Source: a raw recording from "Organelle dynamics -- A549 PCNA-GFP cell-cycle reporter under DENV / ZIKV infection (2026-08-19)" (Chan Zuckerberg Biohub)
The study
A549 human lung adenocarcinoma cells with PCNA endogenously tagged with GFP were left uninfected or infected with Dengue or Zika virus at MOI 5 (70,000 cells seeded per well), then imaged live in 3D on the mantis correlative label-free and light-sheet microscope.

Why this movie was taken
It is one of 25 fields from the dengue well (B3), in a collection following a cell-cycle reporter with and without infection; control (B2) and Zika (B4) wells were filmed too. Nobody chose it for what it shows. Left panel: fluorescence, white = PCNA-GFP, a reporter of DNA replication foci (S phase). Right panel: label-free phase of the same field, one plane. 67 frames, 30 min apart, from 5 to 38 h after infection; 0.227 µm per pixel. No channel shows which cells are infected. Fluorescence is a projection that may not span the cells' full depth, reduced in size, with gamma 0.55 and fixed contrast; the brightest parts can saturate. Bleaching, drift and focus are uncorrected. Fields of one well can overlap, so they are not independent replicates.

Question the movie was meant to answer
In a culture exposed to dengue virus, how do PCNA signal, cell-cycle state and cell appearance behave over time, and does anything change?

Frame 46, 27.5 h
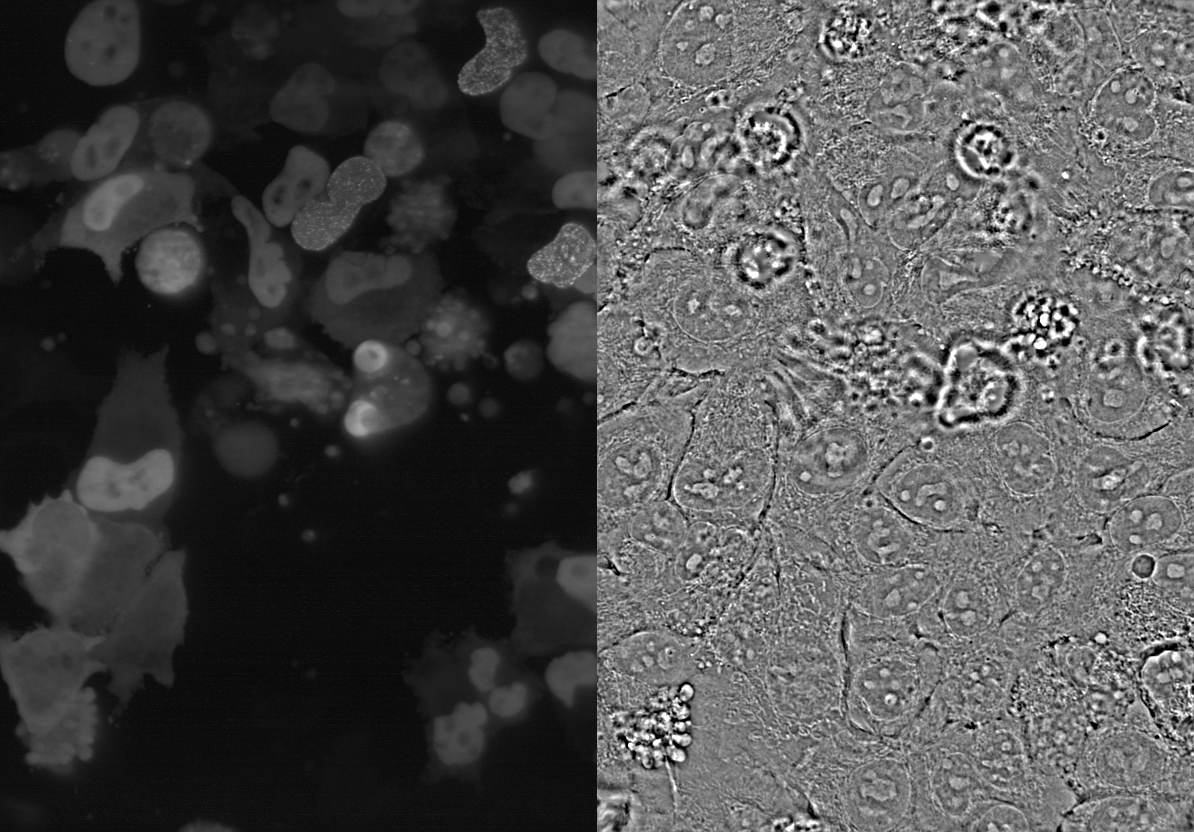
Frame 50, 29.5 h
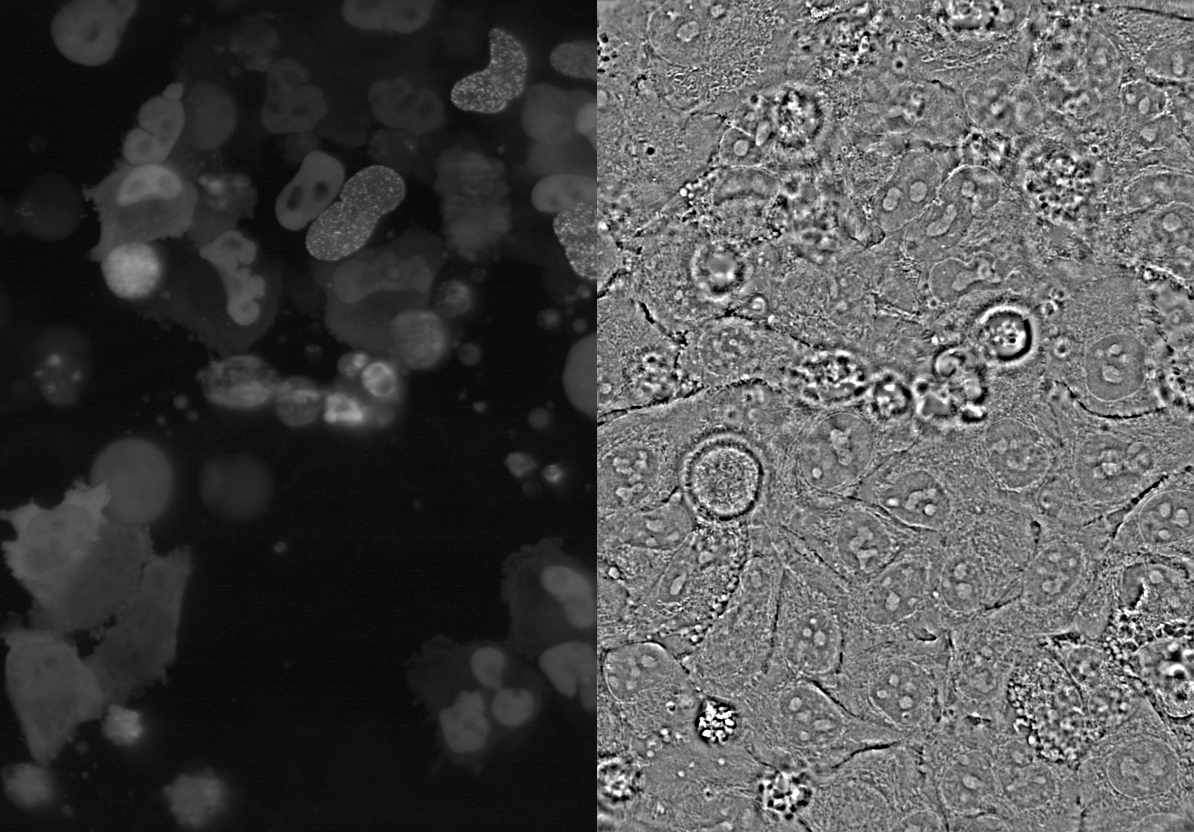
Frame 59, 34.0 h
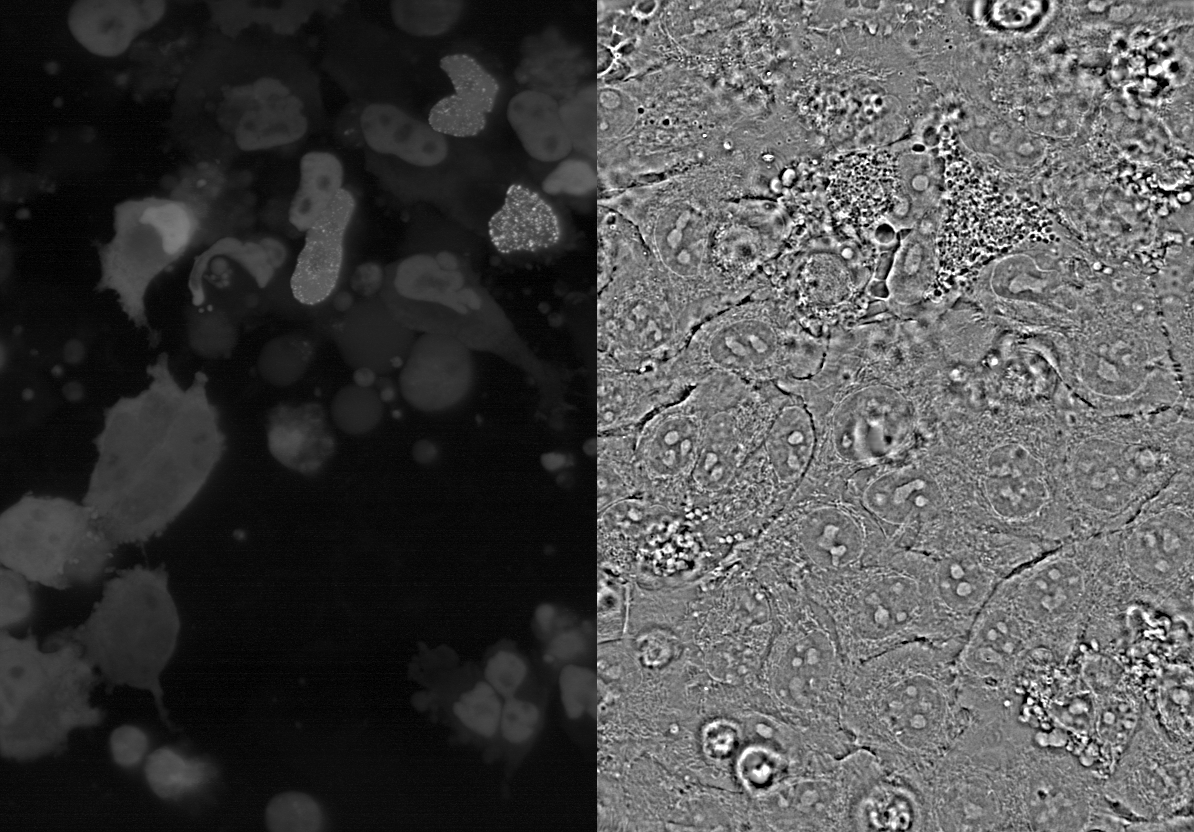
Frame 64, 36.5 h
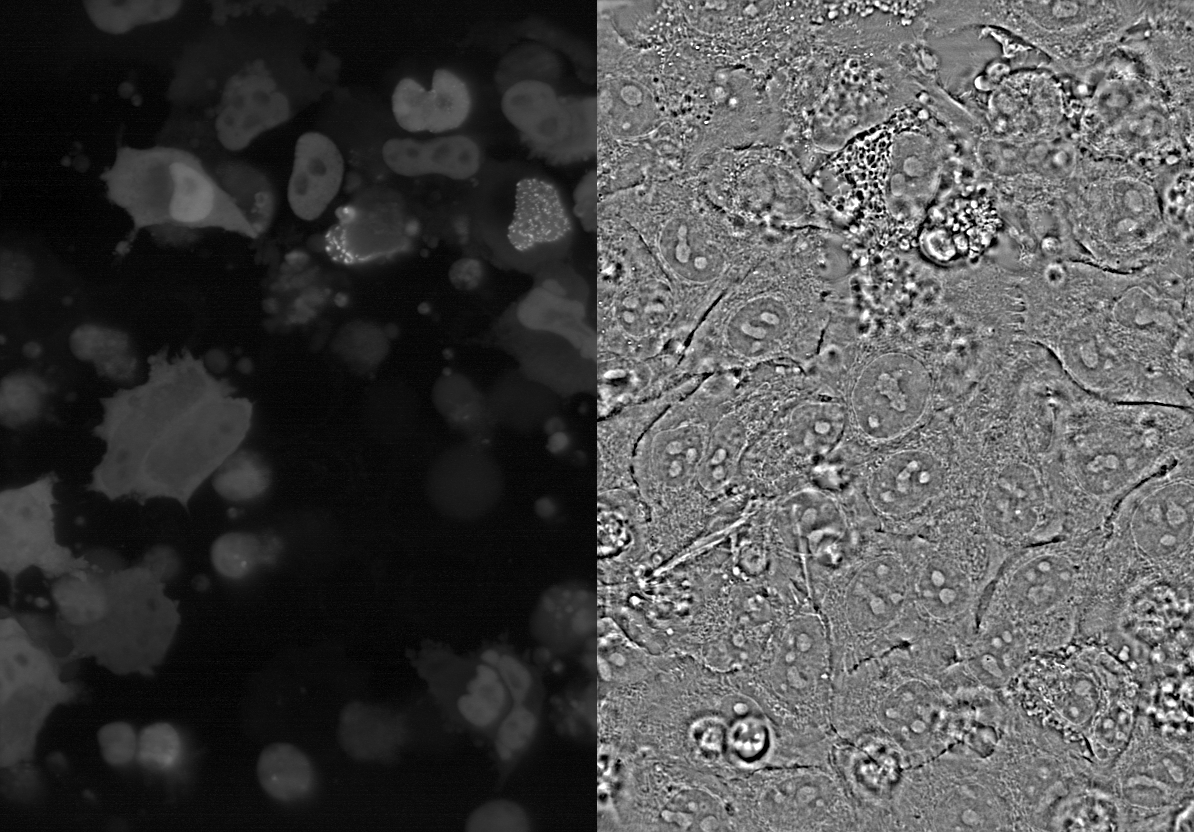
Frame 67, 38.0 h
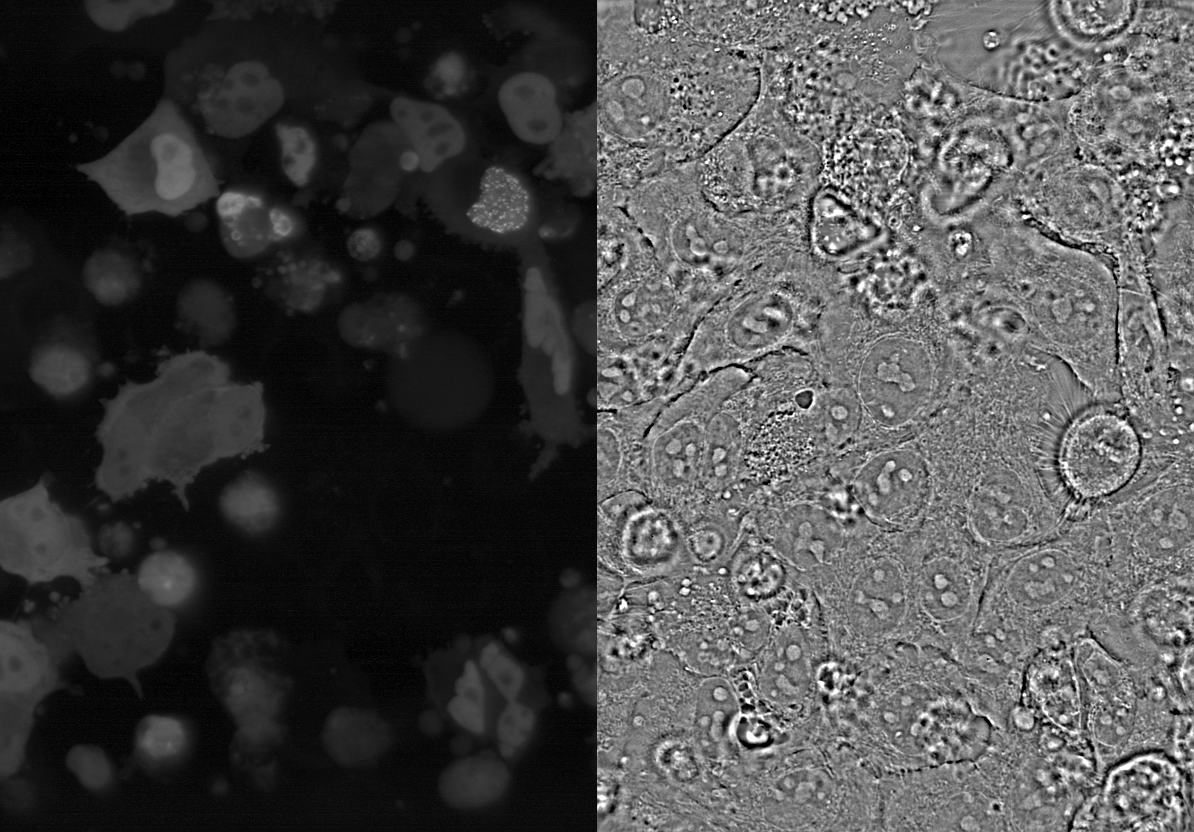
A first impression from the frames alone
A nucleus loses nearly all PCNA foci and regains bright coarse foci without mitosis. Frames: foci are clear at 30.0–30.5 h, PCNA is nearly diffuse from 31.0 to 33.0 h, and coarse bright foci return at 34.0 h and persist to 38.0 h. The nucleus stays intact. The dumbbell nucleus in the same frames keeps its foci, which argues against a field-wide focus loss. Inference: clamps may unload and reload, as in stalled and restarted replication, re-replication from a G2-like state, or a burst of repair synthesis. An ordinary S phase does not pause diffusely for about 2–3 h.

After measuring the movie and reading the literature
DNA copying spots vanish, then return
In a dengue-exposed culture one cell nucleus lost almost all its DNA-copying spots for about two and a half hours and regained them without dividing; one nucleus in another dengue field and one in a Zika field did the same, and none was found in two uninfected fields, but the numbers are too small to link it to infection.

No test of DNA synthesis, full cell depth, infection or stress was possible, so what follows shows PCNA behaviour and only infers replication.

PCNA is the ring that holds DNA polymerases on the template. During S phase it gathers in bright foci; in G1 and G2 it is spread through the nucleus. The first reader saw one nucleus in a dengue-exposed field lose its foci and regain them without dividing. That is correct, for 1 of 18 S-phase tracks in the movie.

The share of nuclear PCNA in foci is 0.08 at 30.5 h, 0.016 at 31.0 h, practically zero at 32.5 h, 0.09 at 33.5 h and 0.15 at 34.0 h. Foci then stay until 38 h and are coarser. The nucleus is tracked without a gap through the event, keeps nucleoli and does not round up.

Could the projection have made this? As foci vanish, the nucleoplasm between them brightens, and it dims when they return; blur alone should not do that. The boundary is half a pixel wider in four of the five diffuse frames, yet equally wide in two later frames with foci. Area and total signal dip as foci return. A depth effect is unlikely but not closed.

The event is local. The dumbbell nucleus gains foci while this one loses them, though it and the crescent nucleus later fade too.

A search with one criterion, followed by inspection, found two more: one nucleus in dengue field 0120 (26-27 h) and one at the edge of a Zika field (28.5-29.5 h). The 0120 nucleus then runs the usual coarse mid-to-late S patterns, as a paused and resumed S phase predicts. That is one of three. Repair synthesis or re-replication remains possible for the original nucleus. Nucleoplasmic signal does not track the foci cleanly in these two.

Counts are 2 of 81 dengue, 1 of 13 Zika and 0 of 37 uninfected S-phase tracks; p = 0.56 for infected against uninfected. Infection, light damage and a dying culture cannot be separated. Dengue and Zika trigger eIF2alpha phosphorylation in A549 cells, and that response can block replication reversibly, but translation arrest was absent with Zika, which counts against this route.

The record has no paper. Abstract-level searches found no report of PCNA foci lost and regained in one nucleus within S phase. The nearest opened paper shows reversible replication block in drug-treated cells; the live on-off-on sequence is what is left as new. I rate it real, rare and repeated, probably a replication pause, cause open.

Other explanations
1. Focus or projection depth hides foci (about 0.1). For: projection may miss depth; area and total dip at frame 58; boundary half a pixel wider in 53-56. Against: frame 57 is diffuse at 2.0 px, residual foci are sharp, nucleoplasm between foci rises. Raw z-stacks not available.
2. Two nuclei exchanging place (about 0.02). Against: continuous track through the event, similar outline.
3. S end then re-replication from G2 (about 0.1). For: returning foci are brighter and coarser; N had foci for many hours. Against: foci before the loss are fine, not late-S clusters. The later course of the 0120 nucleus argues against it there, not in N.
4. Repair PCNA at return (about 0.13). For: many bright foci in a field with much death; the dumbbell nucleus collapses. Against: only the 0120 nucleus, by analogy.
5. Field-wide bleaching or medium change (about 0.03). For: crescent fades in overlapping frames. Against: dumbbell rises as N falls; other fields differ in time.
6. As to cause: light damage or spontaneous replication stress. Not excluded.

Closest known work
Nearest opened: PMC7366693 (passages). Activating the integrated stress response cuts EdU incorporation and fork progression within 1 h, and replication is restored by re-activating eIF2alpha. Same: fast, reversible replication block. Differs: drug-treated, population and fixed-cell assays; no live on-off-on PCNA sequence and no flavivirus in the passages read. Left as new: spontaneous loss and return of PCNA foci in the same nucleus, three nuclei.
PMC10653888 (opened, passages): A549 cells, DENV4 and Zika; eIF2alpha phosphorylation after 12 h, peak 24 h, PKR-dependent; translation arrest with DENV4 but not Zika. Same cell line and time window. No host replication or PCNA in the passages read.
PMC5464964 (opened, passages): endogenous PCNA reporter; foci grow to a maximum at S end, uniform in G2. No mid-S loss and return in the passages read.
PMC3447815 (abstract only): staged S phase by PCNA chromobody.
PMC7349641 (abstract only): p21 displaces PCNA partners in S phase.
PMC9093132 (abstract only): Zika, DNA damage and mitotic catastrophe in neural progenitors.
Direct searches for loss and return of PCNA foci found no match; the search covers titles and abstracts only.

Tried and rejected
A check segmentation merged N with neighbours; a check is used for N. The diffuse control nucleus in a check includes part of the dumbbell in frames 50-59, so only frames 60-62 are used; the dumbbell outline also includes some of that neighbour in early frames. N's outline includes bits of a neighbour in frames 52-57, so totals are approximate. The a check scan did not finish and its hit is not used. Of four strict hits in six movies, one (0128) was rejected by eye. Looser hits inspected were debris, a nucleus-free cell edge, partial texture change that keeps foci or overlap. Loose hits NOT inspected individually: main tracks 79 and 123, 0128 track 176, 0120 track 137, Zika track 45. Fisher tests on event rates are not significant. Fields 0098, 0023 and control 0007 were not opened (limit of five). Raw z, EdU, DNA content, infection and stress-marker tests cannot be run on this archive excerpt.

